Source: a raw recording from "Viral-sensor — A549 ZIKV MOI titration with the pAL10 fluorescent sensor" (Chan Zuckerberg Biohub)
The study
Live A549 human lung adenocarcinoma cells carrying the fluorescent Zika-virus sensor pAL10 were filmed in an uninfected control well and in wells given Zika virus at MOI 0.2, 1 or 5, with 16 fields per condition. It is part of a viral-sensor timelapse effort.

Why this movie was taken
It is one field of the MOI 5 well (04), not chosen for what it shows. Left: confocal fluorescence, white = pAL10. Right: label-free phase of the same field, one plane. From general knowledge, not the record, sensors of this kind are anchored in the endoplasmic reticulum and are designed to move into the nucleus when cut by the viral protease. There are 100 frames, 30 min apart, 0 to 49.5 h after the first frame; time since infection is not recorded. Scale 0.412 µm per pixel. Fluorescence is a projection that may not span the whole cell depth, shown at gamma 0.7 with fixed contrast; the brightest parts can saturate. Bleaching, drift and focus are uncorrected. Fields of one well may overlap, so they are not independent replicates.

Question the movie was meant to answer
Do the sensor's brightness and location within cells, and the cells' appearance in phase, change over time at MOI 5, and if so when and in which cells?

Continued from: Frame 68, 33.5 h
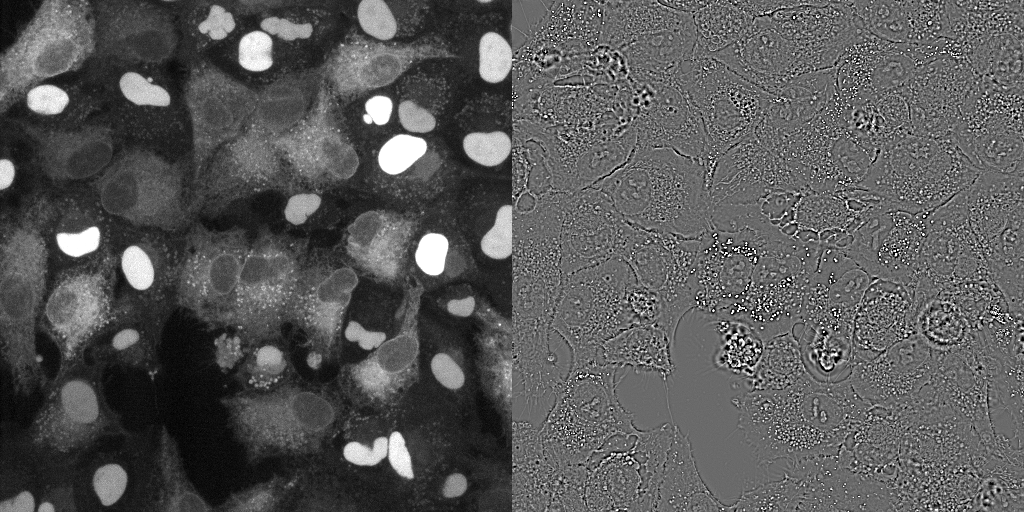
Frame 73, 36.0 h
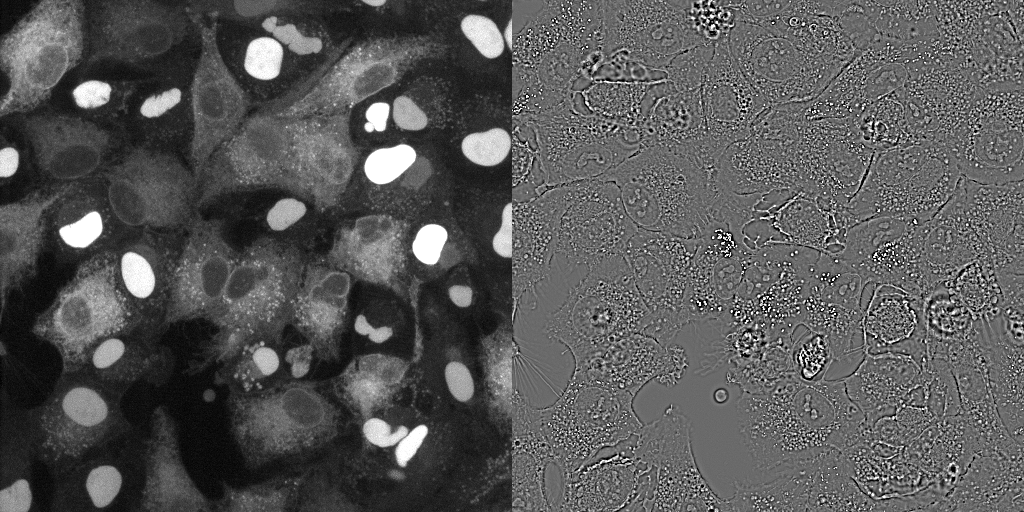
Protease-positive cells continue to die, but strong nuclear deformation again proves survivable. The upper cell with the lobed nucleus still holds freed sensor at 33.5 h and has lost it by 34 h. Its phase texture then coarsens and contracts into a bubbly clump by about 35.5 h, so rupture or leakage probably came before full collapse. A lower-right nucleus shrinks and dims from about 35.5 h to a faint remnant at 36 h, while phase shows its cell contracting behind a thick, refractile edge. It may be leaking, or it may only have lifted out of the imaged depth.

Two upper-left switched nuclei shrink and crumple by 34.5 h, then broaden by 35.5–36 h while keeping their sensor. Their envelopes probably stay intact while cell contraction or volume change deforms them.

The dead central daughter's clump loses its separate punctate signal beside its surviving sister, which now carries rounded, sensor-bearing bodies around its nucleus; dispersal or engulfment is possible.

An unswitched left-edge cell withdraws on retraction fibres, opening another gap by motility rather than death. No new switch is clear.

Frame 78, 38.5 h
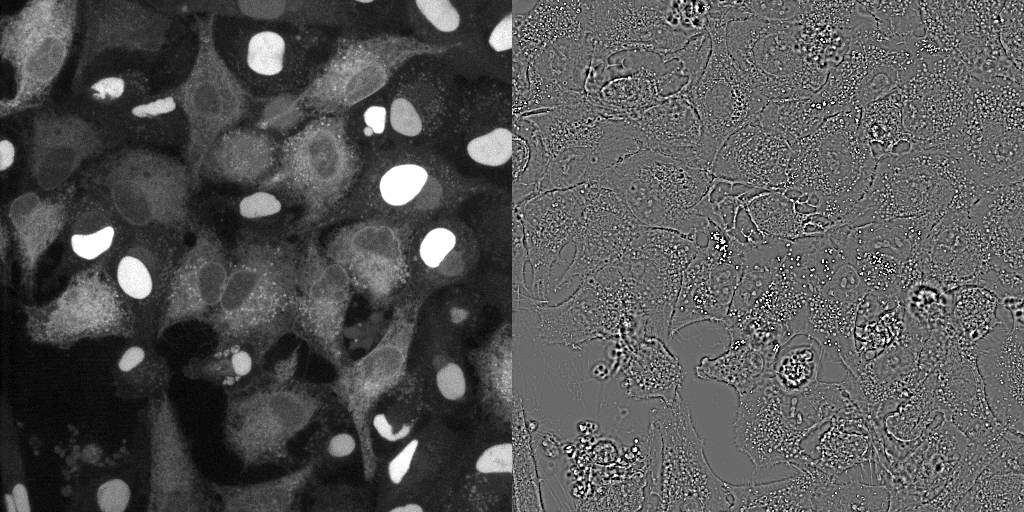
Infected cells probably keep dying at different speeds. The cell with the dumbbell-shaped nucleus, right of the granular group, holds its freed sensor until 36.5 h and loses it by 37 h, then shrinks to a coarse, sensor-poor remnant. A lower-left switched cell has a smooth, bright nucleus at 37.5 h, but by 38 h it is a ragged, dim remnant that blebs into bubbly fragments by 38.5 h, so no visible nuclear deformation preceded its death. The upper lobed nucleus, by contrast, has dimmed by 38 h, as bubbly phase texture develops, and is gone by 38.5 h.

Dimming alone does not mark death. The lower-right nucleus that was a faint remnant at 36 h is compact at 37 h and bright again by 38 h as its cell respreads, so it had probably left the imaged depth. A right-hand nucleus shrinks at 36.5 h, rebounds at 37 h and fades again, so steady leakage is uncertain there too.

The lower-left collapse helps enlarge the left-hand gap, so retraction and motility alone no longer explain it.

An ER-type upper-central cell shows a dark chromosome-like plate at 36.5 h and splits by about 37–37.5 h. The withdrawn left-edge cell rounds, then respreads around a dark nucleus. The bright left-hand ER cell loses nuclear contrast while flat, possibly an early switch or overlying ER.

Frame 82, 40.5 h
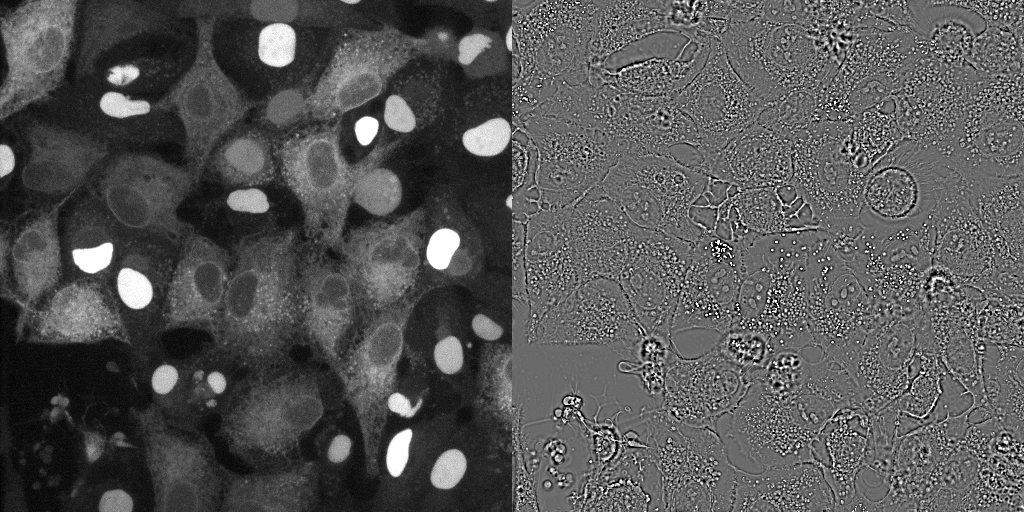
Protease-positive cells still enter mitosis even with very large pools of freed sensor. Right of the ER-type cells, one of the brightest nuclei is intact at 38.5 h; by 39 h its sensor floods the whole flat cell, which then contracts on retraction fibres and is round by 40 h. The cell retains the sensor, so nuclear envelope breakdown on entering mitosis is likelier than plasma-membrane rupture. It has not divided by 40.5 h, so a delayed or failed mitosis remains possible.

An upper-right cell goes further: it disperses its sensor by 39 h, rounds by 39.5 h and forms two bodies by 40 h. At 40.5 h one holds a bright, irregular nucleus, but the other stays round and dim, perhaps from unequal sharing or unfinished reimport.

The upper-central cell that divided at about 37 h makes a late switch through both daughters. Its own nucleus was still darker than its cytoplasm at 36 h, yet by 40.5 h the puncta-rich daughter's nucleus is about twice as bright as its cytoplasm and the smoother daughter's is filled too. As with the lower-left daughters at 12 h, the paired timing suggests a shared inherited infection. The granular central cells remain unswitched, and spreading neighbours fill much of the lower-central gap.

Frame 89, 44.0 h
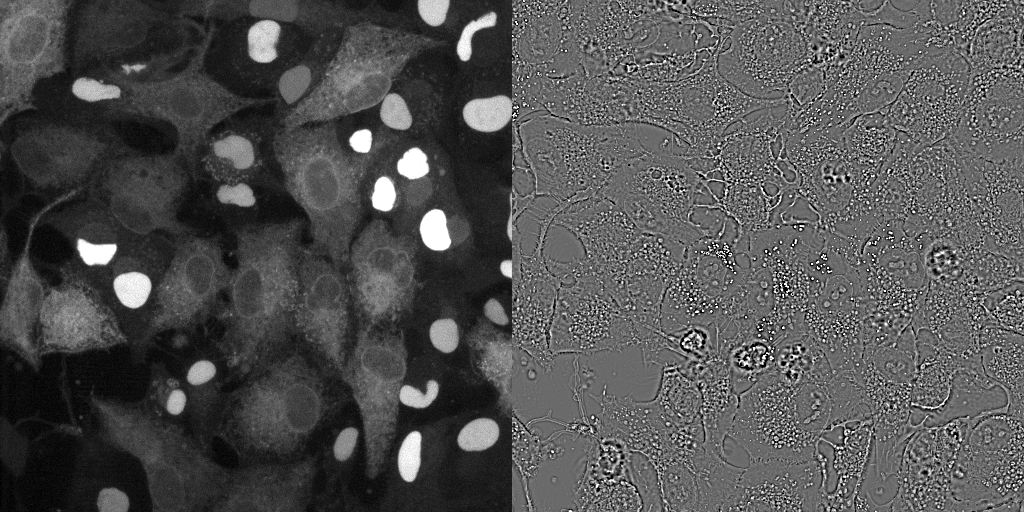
The very bright cell right of the ER-type cells completes a slow mitosis, which argues against both failure and rupture. Its sensor was already dispersed at 39 h and it is still round at 41 h. By 41.5 h it has split in two with nuclei filling, and by 43 h freed sensor is concentrated in both as the cytoplasm dims. The nuclei remain lobed and irregular, perhaps from imperfect chromosome segregation or nuclear reassembly. The dim upper-right daughter also fills its nucleus by 41–41.5 h, so delayed reimport now looks likelier than the leakage I had suggested.

The puncta-rich upper-central cell strengthens its late switch: its nucleus brightens and becomes notched while its cytoplasm dims around coarse puncta.

One upper-left crumpled nucleus dwindles to a faint sliver by 44 h, suggesting slow leakage; its partner persists, so the earlier recovery only delayed loss in one.

The left-edge ER-type cell stretches a long process beside a new gap, while the granular central cells remain unswitched.

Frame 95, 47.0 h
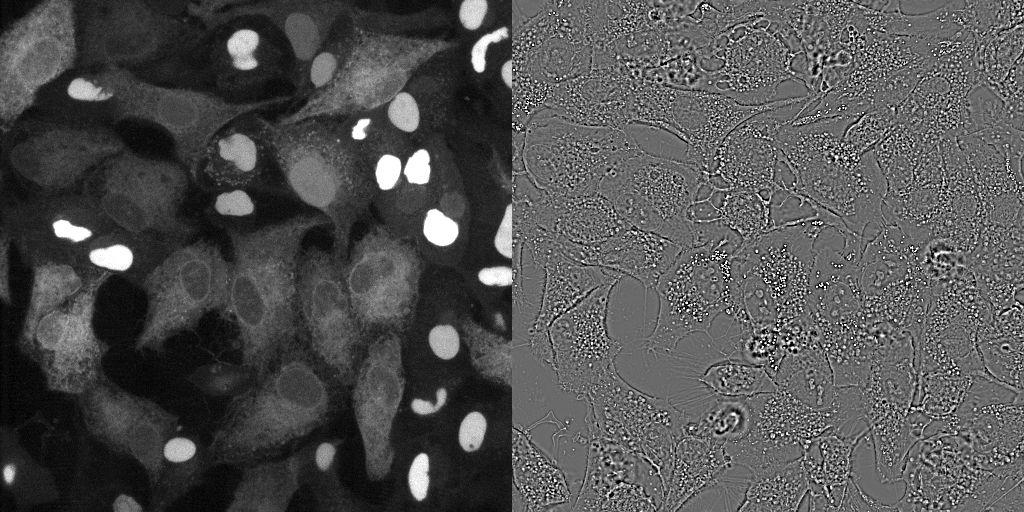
Viral protease activity is probably still reaching new cells this late. The upper-central ER-type cell, right of the two puncta-rich switched nuclei, holds pAL10 around a darker nucleus at 44 h. Its nucleus draws level by about 45 h and clearly outshines the dimming cytoplasm by 46–47 h, while the cell stays flat, again a roughly 2 h switch without mitosis.

A long-switched upper cell now vacuolates. In phase, small clear vacuoles appear around its granular perinuclear zone at about 45 h and form an enlarging ring by 46–47 h, while its two-lobed nucleus keeps its sensor. In other Zika-infected cells, ER-derived vacuoles accompany a paraptosis-like death (PMC9555206), which is a plausible but untested reading here.

Other switched cells fail or change. The upper-left sliver is lost by 44.5 h as a bubbly phase clump forms, and a bright upper-right nucleus has become ragged. Beside the lower-left gap, the surviving sister of the weakly switched central cell contracts on retraction fibres from 45.5 h; its small nucleus shrinks among ring-like bodies and its sensor is faint and diffuse by 46.5 h. The cell has not collapsed, so it may have risen out of the imaged depth, entered mitosis or leaked.

The left-edge cell retracts its long process, widening the gap. Its bright neighbour shows a rimmed nucleus no brighter than its cytoplasm, so overlying ER better explains its earlier loss of contrast. The granular central cells remain unswitched.

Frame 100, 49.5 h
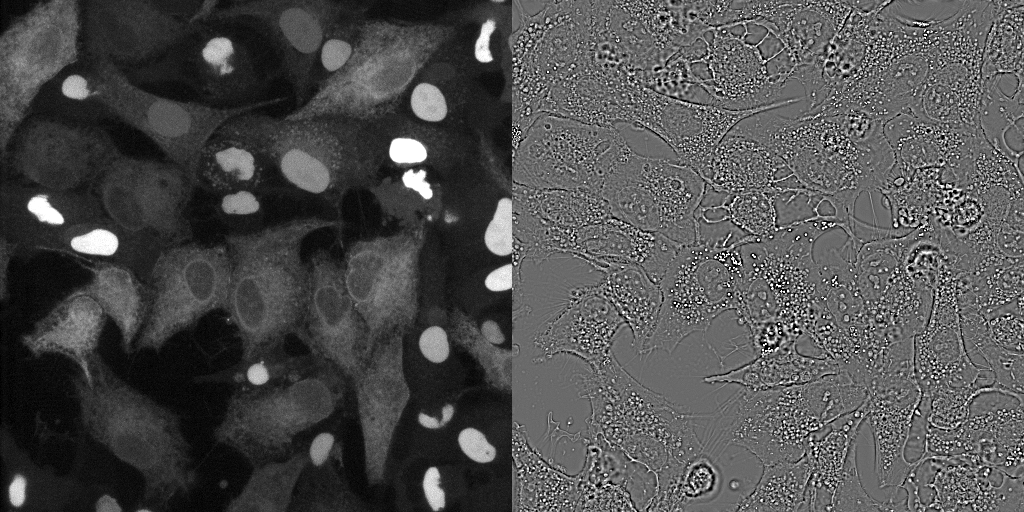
Viral protease activity probably still reaches new cells as others die, so the movie ends with all stages coexisting. In the elongated upper-left ER-type cell, pAL10 rims a darker nucleus at 46.5 h; the nucleus draws level around 47 h and is about 1.5 times as bright as the cytoplasm by 49–49.5 h, without mitosis.

Two very bright cells on the right are lost: one nucleus has gone by 47.5 h, and the other goes from smooth at 47.5 h to bleb clusters at 48 h, though its sensor stays briefly in compact bodies. This suggests apoptosis-like fragmentation, so simple rupture is not the only mode. One of the bright pair born in the slow mitosis turns ragged by 49.5 h as its cell contracts. In the vacuolated upper cell, by contrast, the clear vacuoles around the nuclear zone grow larger while its lobed nucleus still holds sensor.

The contracted gap-edge cell survives: it respreads as a spindle and again shows one small, round, bright nucleus by 49 h. Its total signal returns to the level before it contracted, so the sensor had probably left the imaged depth rather than the cell.

Left-edge ER-type cells retract, widening the gap. The granular central cells remain unswitched; uninfected, resistant or delayed infection cannot be distinguished.

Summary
In A549 cells, ER-anchored pAL10 probably reports Zika protease activity: cleavage frees a reporter that enters the nucleus. At first the sensor fills the ER and rims darker nuclei while cells migrate and divide. The first clear switch comes at about 10 h, roughly a dozen cells follow by 13.5 h, and more than half the sheet by 16.5 h. Individual switches take roughly 2 h, with nuclei filling as the cytoplasm dims, and new ones continue to 49.5 h. Many switched cells divide, including the first responder, dispersing freed sensor and reconcentrating it in daughter nuclei; two pairs of sisters switch together soon after birth.

Probable losses begin at 18 h and recur from 23 h. Nuclear sensor vanishes suddenly or fades, and coarse, contracted or blebbed remains appear. Rupture is likely in some cells, apoptosis-like fragmentation fits others better, and one long-switched cell fills with vacuoles from about 45 h. Motility and mitotic rounding also open gaps, so gaps alone do not show killing. At the end, unswitched, newly switched, strongly positive and dying cells coexist.

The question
The movie largely answers it. Sensor location clearly changes: rimmed, dark nuclei at 0 h, many filled nuclei at 18.5 h, and both kinds still present at 26.5, 38.5 and 49.5 h. A second field of this well follows a similar timing. In three uninfected fields, cells divide and a few round or die, but no comparable set of bright, filled nuclei appears in 49.5 h, which makes mitosis or imaging alone an unlikely cause. Many switched nuclei brighten as their cytoplasm dims, although saturation limits measurement. Dimming of the overall ER-type signal is not informative, since uninfected fields lose a similar two-fifths to one-half. In phase, most switched cells initially stay flat; contracted or blebbed remains accumulate later, mostly but not only where switched cells were. Several cells have not switched by the end. Without infection times or an independent viral marker, the link to Zika in each cell, and to each death, is inferred, and one MOI gives no dose effect.

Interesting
Protease-positive cells divide. Daughters usually refill their nuclei within about an hour, so a diffuse signal can mean mitosis rather than leakage or absence of infection. I am confident of this behaviour, less so that infection leaves division normal: one very bright cell stayed dispersed for over 2 h and made lobed nuclei. Chromatin and viral-antigen markers with lineage tracking would test it.

The granular central lineage divides near 26 h yet keeps dark nuclei through 49 h beside switched cells. Persistence is fairly certain; resistance, missed infection or poor sensor cleavage are guesses. Puncta also occur in uninfected fields, so they need not mark infection. Staining for viral RNA and NS3, and expressing the protease directly in sorted granular cells, would separate these.

Sensor loss often precedes visible collapse, but dimming is not always loss: two contracted cells faded to remnants near 36 and 46.5 h and were bright again within about 2–3 h, probably after leaving the imaged depth. Nuclear deformation can likewise recover, persist for hours or end in loss. I am moderately sure of the order, but 30-min sampling hides the mechanism. Faster full-depth imaging with membrane-impermeant dye, lamin and caspase reporters, with and without death inhibitors, would distinguish rupture, nuclear leakage, vacuolating death and apoptosis.

